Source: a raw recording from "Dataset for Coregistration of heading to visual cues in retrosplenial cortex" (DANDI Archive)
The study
The authors image calcium activity in mouse retrosplenial cortex, in local neurons or incoming axons, to ask how this region aligns the sense of heading with visual landmarks. Awake mice are head-fixed in an air-floated circular chamber with cues on its wall; a motor turns the chamber and the mouse walks with the floor, so heading relative to the cues changed while the head stayed still.

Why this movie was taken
It is one of many recordings, not chosen for its content. Two-photon imaging through a cranial window (920 nm) of axons and boutons from the anterodorsal thalamic nucleus in male mouse SKKS094, virally labelled with GCaMP (6s in the file, 7b in the paper), brighter when an axon is active. The file's plane description says "soma"; the caption says axons. Identical cues were on opposite walls; lighting is not recorded. One grey fluorescence panel, 1.82 µm per pixel, about 690 µm across. An excerpt of 0 to 53.7 s, 180 frames of about 0.3 s, each averaging 3 raw frames, binned 2x2 and lightly smoothed; fixed contrast, no motion or bleaching correction. Chamber still until 3.8 s, then turning at about 20 degrees/s from 3.9 s; full turns completed at 22.6 and 40.8 s. The picture may be rotated or mirrored.

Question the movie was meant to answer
Does the fluorescence of these axons and boutons change over time, where, and does any change relate to chamber rotation or heading?

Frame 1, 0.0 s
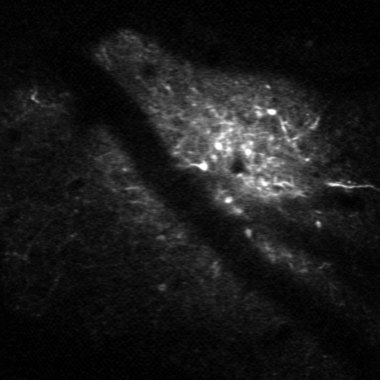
Axons from the anterodorsal thalamic nucleus carry head-direction signals into retrosplenial cortex. In other work, each such cell fires mainly when the head points one way, so the population acts as a compass; local retrosplenial circuits combine it with visual landmarks. Spikes open calcium channels in axons and boutons, and GCaMP brightens within a fraction of a second, then fades more slowly. Rotating the mouse past identical opposite cues should therefore recruit different axons in turn: a true heading signal would recur once per turn, whereas a purely cue-driven one could recur twice.

For now the chamber is still, so this is a single-heading baseline. Labelled axons form a dense mesh on one side of a dark oblique band, probably the shadow of a large surface vein, and are sparser or dimmer on the other. A few long processes stand out, but most boutons merge into neuropil at this resolution. Several bright round bodies, roughly 10–15 µm across, one with a tapering process, are too large for ordinary boutons; they may be labelled somata, swollen axons or autofluorescent cells. Smaller dark gaps are probably unlabelled somata or vessels. Brightness here mixes expression, depth and calcium, so one frame cannot show which axons are active.

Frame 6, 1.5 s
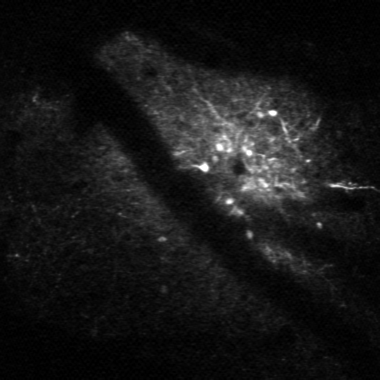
The brain has probably shifted by a few micrometres in depth under the objective, bringing a neighbouring layer of axons into focus. By 0.9 s a long, straight process runs toward the cluster of bright bodies and a shorter one appears beside the uppermost body. Meanwhile, parts of the fine mesh fade, as do a branched axon and one round body across the vein, while another body there brightens. This exchange spans much of the field and comes with a sideways displacement of about 2–3 µm. Most large round bodies stay bright, as expected if they are thick enough to remain in focus when thin axons do not.

Awake mice often move the brain this way when they step, groom or adjust posture. Calcium entry could also light a whole axon within this time, so some activity may be mixed in. With the chamber still, none of this reflects a heading change, and appearing or disappearing axons alone will not demonstrate tuning later.

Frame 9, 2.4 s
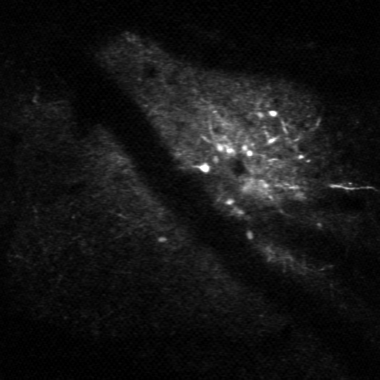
The brain is probably still drifting in depth, carrying the axons through focus over about 0.9 s. The long straight process fades steadily and is mostly lost by 2.4 s, as does the short one beside the uppermost body. Meanwhile a short branched process with a bright swelling, a compact spot nearby and a thin process rising beside the paired round bodies sharpen in step from 1.8 s. Across the vein, the faint lower body vanishes while its neighbour stays distinct. This looks more like further movement in the same direction than a return to the starting plane.

The thalamic mesh also dims over much of the field. Fading calcium after a burst of firing could contribute, but so could moving into a more sparsely labelled layer, and the simultaneous gains and losses favour movement. Most large bodies barely change and shift sideways only a micrometre or two. The chamber is still stationary, so this turnover sets a motion-driven background for judging later changes.

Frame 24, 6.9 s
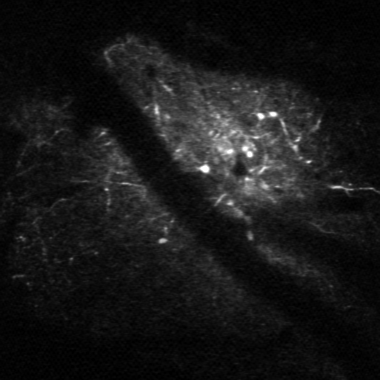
The chamber has now turned about 60 degrees, but the brain moving in depth, probably as the mouse begins walking, still explains most of the change. The mesh and its fine processes alter little as rotation begins, then the branched process with the swelling and the axon at the far edge fade by 4.8 s. By 5.4 s the dim partner of the uppermost body has become bright, with thin branches radiating from it. Those branches suggest a labelled cell or a branching axon coming into focus, though calcium could add to its brightness.

The largest change comes between 6.0 and 6.9 s, when long axons sharpen together on both sides of the vein. Meanwhile one clustered body blurs, another near the vein dims, and structures shift about 2 µm. Heading tuning should recruit only a subset of axons, so such widespread exchange favours a new focal plane, although arousal or locomotion could also drive broad firing. Only recurrence at matching headings on later turns could support tuning.

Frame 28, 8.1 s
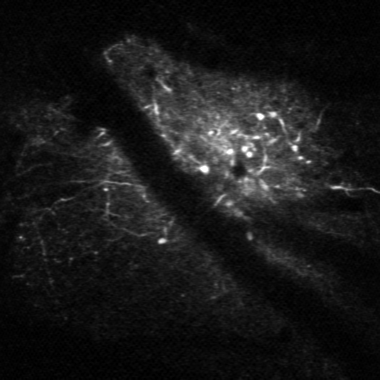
A connected arbor of thalamic axons across the vein is probably firing as the chamber turns from about 56 to 79 degrees. Its horizontal axon and upright branch, already emerging at 6.9 s, strengthen steadily, and by 7.8 s the branch descends further and curves toward the round body while fine neighbouring fibres brighten with it. Spikes spreading through one arbor would load its connected branches with calcium together and over about a second, as here.

On the other side of the vein, an arc beside the dark gap becomes continuous from 7.2 s, a short oblique segment near the narrow end of the mesh and a tuft at the vein edge stay bright, and a process reaches the vein-edge body by 7.8 s. A thin fibre at the far side and some fine speckle fade. From 7.2 s the large bodies hold both position and brightness, so a depth change of several micrometres is unlikely now, although a smaller one could still affect thin axons. Return of this arbor near the same heading would support tuning.

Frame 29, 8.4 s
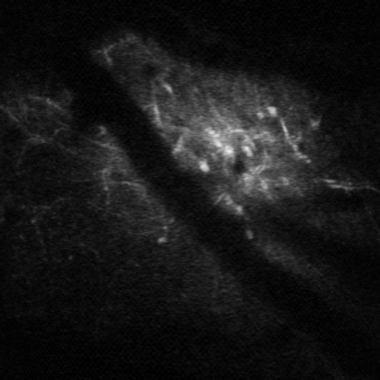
The brain most likely jolts abruptly under the objective, by more than in earlier shifts, carrying much of the thalamic arbor out of focus within one 0.3 s frame. The arbor across the vein loses its curving branch and most fine fibres, while other axons appear farther along that side. On the meshwork side, the clustered round bodies smear into elongated patches and one of the upper pair dims sharply. Even the thick bodies change, so the depth shift may approach their own size, about 10 µm; some also move roughly 5 µm sideways. The doubled far-edge axon fits movement during the averaged frame.

GCaMP6s and 7b normally fade too slowly for such sharp, widespread loss to be calcium clearance. The mouse probably made a vigorous step or postural adjustment. The chamber has turned about 90 degrees, but smooth rotation does not predict this jolt, so the arbor's disappearance cannot be read as leaving a preferred heading.

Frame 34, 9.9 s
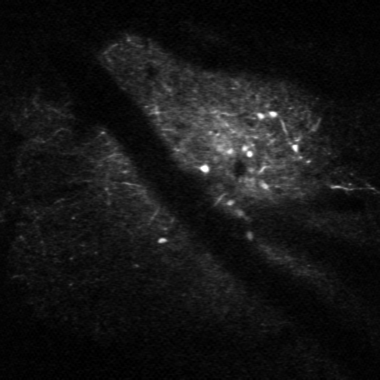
The brain is probably settling after the jolt, and the thalamic arbor that it carried out of focus partly returns as the chamber turns from about 90 to 114 degrees. By 9.0 s the smeared patches beside the dark gap resolve into compact round bodies, both upper bodies are bright again, and the swelling at the lower end of the oblique process regains its earlier brightness. Across the vein the horizontal axon and its upright branch reappear at roughly half strength, so much of the loss at 8.4 s was movement.

They then weaken only gradually to 9.9 s, together with the branched axons farther out and, modestly, the mesh. From 9.3 s the large bodies hold steady in shape and position, so slow calcium clearance after a burst is the better reading of this later fading. A thin axon running from the vein edge toward the upper pair appears by 9.3 s, then mostly fades by 9.9 s, leaving a short segment. A brief burst of spikes could do this, but so could a micrometre or two of depth drift, which thick bodies would hide.

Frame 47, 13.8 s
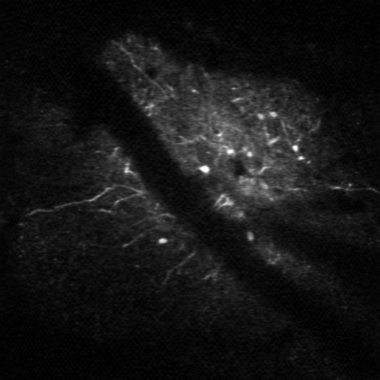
Individual thalamic arbors are probably switching on in sequence as the chamber turns from about 114 to 190 degrees. Fine processes fade until 11.1 s, leaving smooth neuropil. By 12.0 s a long arching axon and a branched terminal across the vein, a branching loop at the opposite vein edge and fibres beside the dark gap have all brightened. The arching axon lies close to the arbor active at 8 s but follows a different path, so it is a second axon rather than the first one returning. The axon and loop persist to 13.8 s, whereas a separate group of branches below the round body appears only at 13.2 s and is already fading.

The large bodies and dark gaps stay in place with little change of shape, so sustained, staggered signals fit spikes loading whole branches with calcium better than the earlier jolt does. Near-synchronous gains on both sides of the vein, with the upper pair dimming, still allow a small depth shift. A heading signal should bring the arching axon back near 30–31 s; a purely cue-driven one could return near 21 s.

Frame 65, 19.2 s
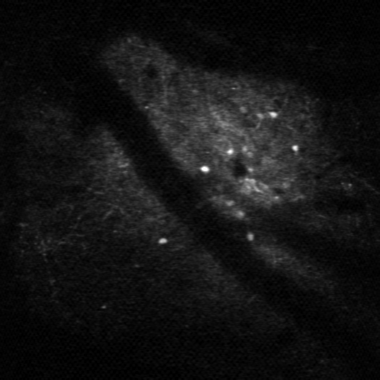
The thalamic axons active around 12–14 s are probably falling silent as the chamber turns from about 190 to 295 degrees, while a smaller group fires twice. The arching axon across the vein loses much of its brightness by about 15 s, then lingers as a faint trace until about 17.4 s; the loop at the opposite vein edge breaks up more slowly, by 16.5 s. This graded decay over seconds fits GCaMP unbinding and calcium clearance better than the one-frame losses of the 8.4 s jolt.

A tangle of processes below the dark gap brightens by 14.1–14.4 s, near 200 degrees, weakens by about 16.5 s, then brightens more strongly by 17.4 s, near 260 degrees, joined by a short fibre and a beaded process across the vein. All are weaker by 19.2 s. The brain jumps sideways by about 5 µm at 15.0 s and returns within a frame or two, but the tangle is up before and after it, and the vein-edge body stays bright. Two bursts about 60 degrees apart are broader than a single sharp preferred heading would give. If the tangle is heading-tuned, it should return between about 32 and 36 s; a cue-driven response could also appear near 23–27 s.

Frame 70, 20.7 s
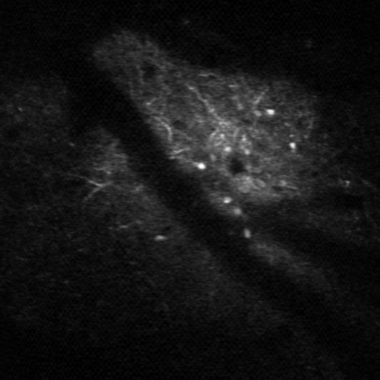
Several thalamic axons light up together as the chamber turns from about 295 to 325 degrees, through firing, a rising or sinking brain, or both. Little changes until 19.8 s. Then a jagged process along the vein edge strengthens and joins the bright body there, while a branched axon emerges across the vein. By 20.4 s a straight fibre leading toward the round cluster and a short one above the upper body have joined them. The large bodies stay put during this 0.9 s rise, so calcium loading of whole branches is plausible, though a vertical shift would also do this on both sides at once.

By 20.7 s the brain has clearly jumped, by about 7–8 µm sideways: the vein-edge process breaks up, the axon across the vein loses its long descending branch, and the body there elongates. That makes preceding depth movement more plausible. The timing approaches the cue-driven prediction near 21 s, but the branched axon across the vein follows a different path from the arching one of 12–14 s, which stays dark, so these events do not support that prediction.

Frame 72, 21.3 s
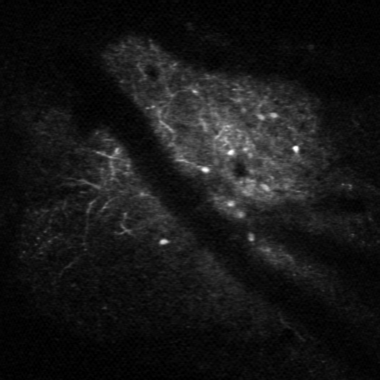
The brain is most likely rebounding after its jump, and a new set of thalamic axons comes up across the vein as the chamber turns from about 325 to 337 degrees, through refocusing, firing or both. Large bodies on both sides of the vein move together by about 7–10 µm. By 21.0 s the straight oblique axon is already fading while branches emerge across the vein; by 21.3 s that axon is nearly gone, and a long descending axon, rows of bouton-like spots and a three-armed terminal are sharp. The dim upper body reappears as its partner dims, and the body across the vein becomes compact, so thick structures are changing focus too.

This set is not the one of 12–14 s. The axon now descends away from the vein where the earlier one arched along it, the terminal lies in another place, and the loop at the opposite vein edge is absent. Half a turn after 12–14 s, a purely cue-driven response should have brought the same arbor back, so its absence counts against that account, although the jolt prevents a clean test.

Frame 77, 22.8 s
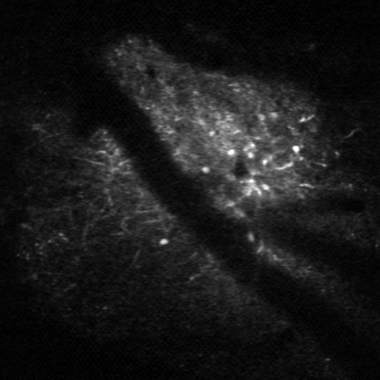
One group of thalamic axons gives way to another over about 1.5 s as the chamber completes its first turn, probably through both a depth shift and firing. The arc and the process at the mesh side of the vein fade steadily and are largely gone by 22.2 s, and the three-armed terminal across the vein breaks up. Meanwhile a curved process leading from the bright body near the far edge sharpens from 21.9 s, then short thick branches below the dark gap form a star by 22.8 s, joined by fine fibres across the vein. Large bodies hold their sideways position, but the dark gap narrows, the vein-edge body dims and the paired round bodies brighten, as a vertical shift predicts.

Calcium entry could add to the star's abrupt rise. The star lies in the same place as the tangle of 14–18 s but its branches radiate differently, so it is probably a neighbouring arbor, not the tangle returning. At 22.8 s the short oblique segment in the mesh and the tuft at the vein edge, last bright near 7–8 s, also return. They do so near 6 degrees rather than 56–79, while the thick bodies show a different focus, so neither heading nor a revisited depth explains them well.

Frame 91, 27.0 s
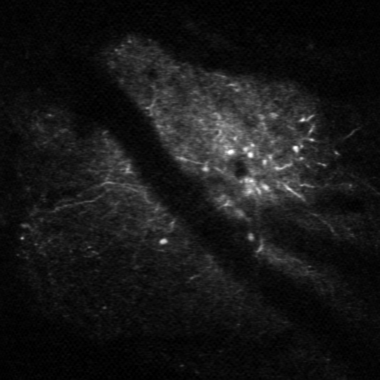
The thalamic axons are probably firing in turn, with some slow movement through focus, as the chamber turns from about 6 to 89 degrees. Fine fibres across the vein fade first. By 24.3 s two fibres sharpen in the upper mesh, then weaken by about 25.5 s. An oblique process beside the star strengthens from 25.5 s, and branches near the far edge join it. By 26.4 s a process reaches the vein-edge body, and by 27.0 s a long arching axon stands out across the vein. The large bodies hold their place, so staggered calcium loading is plausible. However, the dark gap becomes rounder, a small body above it fades and the star blurs, so focus probably drifts as well.

The arching axon's outer length retraces the axon of 12–14 s, with another fibre beside it near the vein. That axon was active at about 155–190 degrees on the first turn and now appears near 90, well before the heading at which tuning would predict it. The arbor active near 75 degrees on the first turn follows a different path and does not return here. Both comparisons count against fixed heading tuning. The tangle shows no clear half-turn return either: what glows below the dark gap is the star.

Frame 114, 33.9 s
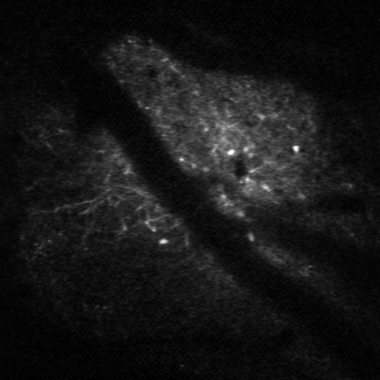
The thalamic axons turn over almost completely as the chamber goes from about 89 to 225 degrees, and several known arbors take turns, probably by firing, with slow focal drift mixed in. As the arching axon fades, the tuft at the vein edge, the short oblique segment and a compact bright spot with fibres around the round cluster rise together at 28.2–29.1 s, near 115–130 degrees, then decay over about two seconds. The same group shone near 56–79 and 6 degrees before, among thick bodies of quite different brightness, so a revisited focal plane alone does not explain it.

By 30.6 s mostly smooth neuropil remains. By 31.5 s a descending axon across the vein and a long straight one in the mesh appear together; both are faint or gone by 32.7 s. The arching axon then returns at 32.4–33.3 s, near 195–215 degrees, with its terminal and the structure at the opposite vein edge, as at 12–14 s. This is 1–2 s after the heading prediction, so it is the first support for tuning of this axon. Its partial appearance near 90 degrees on the same turn still does not fit. By 33.9 s it dims, while finer branches and a jagged terminal emerge near the round body.

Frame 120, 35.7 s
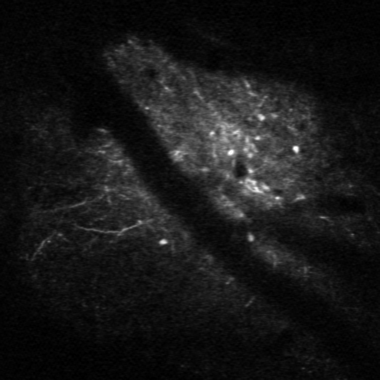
A tangle of thalamic axons below the dark gap comes up again as the chamber turns from about 225 to 260 degrees, close to the heading of its stronger burst on the first turn. It begins to brighten by 34.2 s, is strong by 34.8 s and stays so to 35.7 s, with nearly the same branching as at 17.4–18 s. The large round bodies barely move and the dark gap changes little, so calcium loading by a heading-tuned burst is more plausible here than for most earlier changes. Still, two passes cannot prove tuning, and the first turn's earlier burst near 200 degrees is not repeated.

Across the vein, the jagged terminal, already dimming, is lost within one frame at 34.8 s, faster than GCaMP usually clears, just as a long curved axon and a far-edge fibre sharpen, so focus probably shifts too. In the mesh a straight fibre follows. From 35.1 s the tuft at the vein edge, the oblique segment and the compact spot near the round cluster rise once more, now near 255 degrees. Their return so far from 6, 70 and 120 degrees makes a single preferred heading for this group unlikely.

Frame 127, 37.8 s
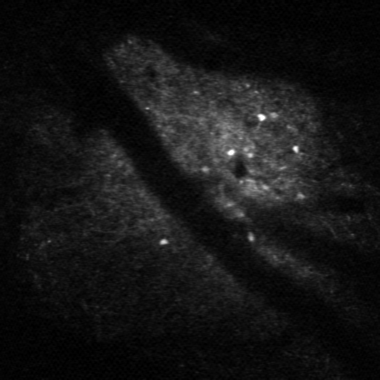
The thalamic tangle below the dark gap is probably falling silent as the chamber turns from about 259 to 301 degrees. It stays strong to 36.3 s, then loses its separate bright strands over about 1.5 s, leaving a diffuse glow. Across the vein, the curved axon weakens steadily from 36.0 s and is almost gone by 37.5 s, as spikes stopping and calcium clearing would predict. The tangle also weakened by 295 degrees on the first turn, so its decline now roughly matches across two passes, modestly strengthening the case for heading tuning. Its onset matches less well, near 230 degrees here but near 200 before.

Focus still drifts, however. By 36.0 s the uppermost body brightens and a round dark gap, probably an unlabelled soma or vessel, sharpens beside it, while a compact body at the vein edge becomes clearer from 36.6 s. With fine fibres fading into smooth neuropil on both sides, depth change probably contributes to the widespread loss. A heading-tuned tangle should begin returning near 52–53 s at the latest, with surrounding bodies in similar focus.

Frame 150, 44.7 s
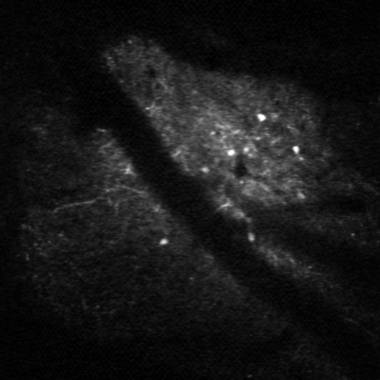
Thalamic arbors are probably firing in sequence as the chamber turns from about 301 to 79 degrees, completing its second turn. After mostly smooth neuropil near 40 s, a forked process beside the dark gap and a process reaching the vein-edge body are up by 41.4 s, near 13 degrees. Both weaken from 43.5 s and have largely gone by 44.7 s, while by 43.5 s, near 55 degrees, the long arching axon and a bright terminal light up across the vein, with a branched terminal at the opposite vein edge, and persist. Gains and losses staggered over seconds, with most bright bodies fixed, fit calcium loading and clearing.

This is the arching axon of 12–14 s. It was active near 155–190 degrees on the first turn, and near 90 and 195–215 on the second, so its return at 55–79 degrees argues against a fixed preferred heading; the arbor that lit near 75 degrees on the first turn is a different one. The repeated brightening of the same branches and terminal together makes real firing more convincing than any link to chamber heading. The vein-edge body brightens then dims, and the dark gap beside the uppermost body blurs, so focal drift probably contributes too.

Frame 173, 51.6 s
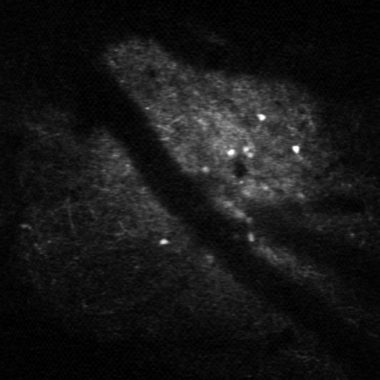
Two known groups of thalamic axons fire in overlapping succession, probably, and then fall silent as the chamber turns from about 79 to 215 degrees. From 44.7 to 46.2 s, near 80–110 degrees, the arching axon dims while the tuft at the vein edge, the oblique segment and the compact spot with looping fibres around the round cluster rise together. This is their fifth clear appearance, after ones near 70, 6, 120 and 255 degrees. They fade gradually over about two seconds, not all at once.

By 47.1 s, near 125 degrees, the arching axon, its curved descending branch and the branched terminal at the opposite vein edge are brighter than just before, and a hooked, beaded process below the uppermost body lights up with them. They fade over about three seconds while most large bodies hold still, which suits calcium clearing, though slow depth drift could also take them on both sides of the vein. On the second turn the arching axon was dark near 125–160 degrees, so this peak again shows reliable branches at an unreliable heading. By 51.6 s the mesh is smooth, with a thin straight fibre across the vein. The tangle's latest expected heading is only now approaching, and just a diffuse glow marks its place.

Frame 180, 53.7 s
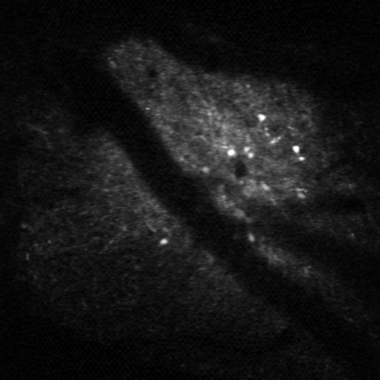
Some thalamic axons in the mesh are probably starting to fire again as the chamber turns from about 215 to 256 degrees, but not the tangle I predicted. A beaded, hooked process below the uppermost body is faint at 52.8 s, clear by 53.1 s and still bright at 53.7 s. Bouton for bouton it is the process that shone at 47.1–48.9 s, near 125–160 degrees, and a similar hook was bright while the chamber was still at 2–4 s and again near 190 degrees at 13.8 s. A bouton-like spot beside the far-edge body and short strands near the round cluster come up with it. Because the large bodies hold still, spikes loading branches with calcium are plausible. Yet several structures sharpen together, and across the vein an oblique fibre appears at 52.2 s, fades, then partly returns, so a small depth shift probably contributes.

Below the dark gap, the glow gains only a thin strand, although the tangle was already strong near 241 degrees on the second turn and had first risen near 200 on the first. This weakens the case for heading tuning, but the excerpt ends before its full window has passed. The same arbors clearly return again and again; their link to chamber heading remains unproven.

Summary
Axons from the anterodorsal thalamic nucleus carry head-direction signals into retrosplenial cortex. In other work each cell fires around one preferred heading, and calcium entering with spikes brightens GCaMP. Here axons changed throughout, for two reasons. The brain moved: slow turnover came with the chamber still (0–2.4 s), and jolts of about 4–10 µm came at 8.4, 15.0 and 20.7–21.3 s. Axial shifts of a few micrometres can mimic activity in structures as small as boutons (PMC7318612). But whole arbors also rose within about a second, faded over two or three, and returned later with the same branches, among thick bodies of quite different brightness. That is better explained by repeated firing than by a revisited depth. One group (a vein-edge tuft, an oblique segment and a compact spot beside the round cluster) shone at about 7, 23, 28, 35 and 46 s. A long arching axon shone at 12–14, 33, 44 and 47 s, and partly at 27 s. A tangle below the dark gap shone at 14–18 and 34–37 s. The tissue did not return to its starting state: the far-edge axon had faded by about 15 s, and a bright body beyond the round cluster, up by 7 s, stayed to the end, so slow depth drift probably accumulated.

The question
Partly. Fluorescence clearly changes, in the mesh, along the vein edge and in long axons across the vein. A consistent relation to heading was not found. Measured from the start, the first group appeared near 70, 6, 120, 255 and 95 degrees, and the arching axon near 155–190, 90, 205, 70 and 125. The axon active near 75 degrees on the first turn was a different one and did not return. The best evidence for heading is the tangle, strong near 260 degrees on the first turn and 230–265 on the second; against it are its earlier burst near 200 degrees and its absence up to 256 on the third. Recurring groups did not keep the same heading profile from turn to turn, whereas a simulated tuned axon in the same comparison did so strongly. No consistent half-turn repetition emerged. Turnover began before rotation, so rotation is not needed for change. Fewer than three full turns, at one speed and direction, leave weak or drifting tuning possible.

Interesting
1. Bright round bodies, several beside the vein, mostly outlast the flickering axons, though some fade over tens of seconds. They could be labelled somata, swollen axons or autofluorescent perivascular macrophages. Thalamic axons alone should not bring somata here, but identity is unknown. Broad-spectrum imaging, then histology with neuronal and macrophage markers, would tell.

2. The same axons return but at changing headings. The internal compass may have slipped relative to the chamber: in restrained or disoriented rats, such cells keep firing without fixed direction when rotated, and visible landmarks spare stability (PMC9770022); in mice the signal can drift in darkness (PMC10932540). Identical opposite cues, or lights off, could permit this. A second field in the same mouse also showed patterns returning, about 25 and 39 s apart instead of once per 18.8 s turn. Slip is a guess. Decoding whether all axons shift together, with lighting recorded, one distinctive cue and turns in both directions, would test it.

3. Three jolts came about six seconds apart, then sideways movement stayed within about 2 µm to the end, suggesting bouts of stepping or postural adjustment rather than smooth rotation. Movement is seen; its behavioural cause is only a guess. Paw video and a motion-stable second fluorophore with rapid depth stacks would test it, and would show whether arousal or locomotion also raises thalamic calcium.

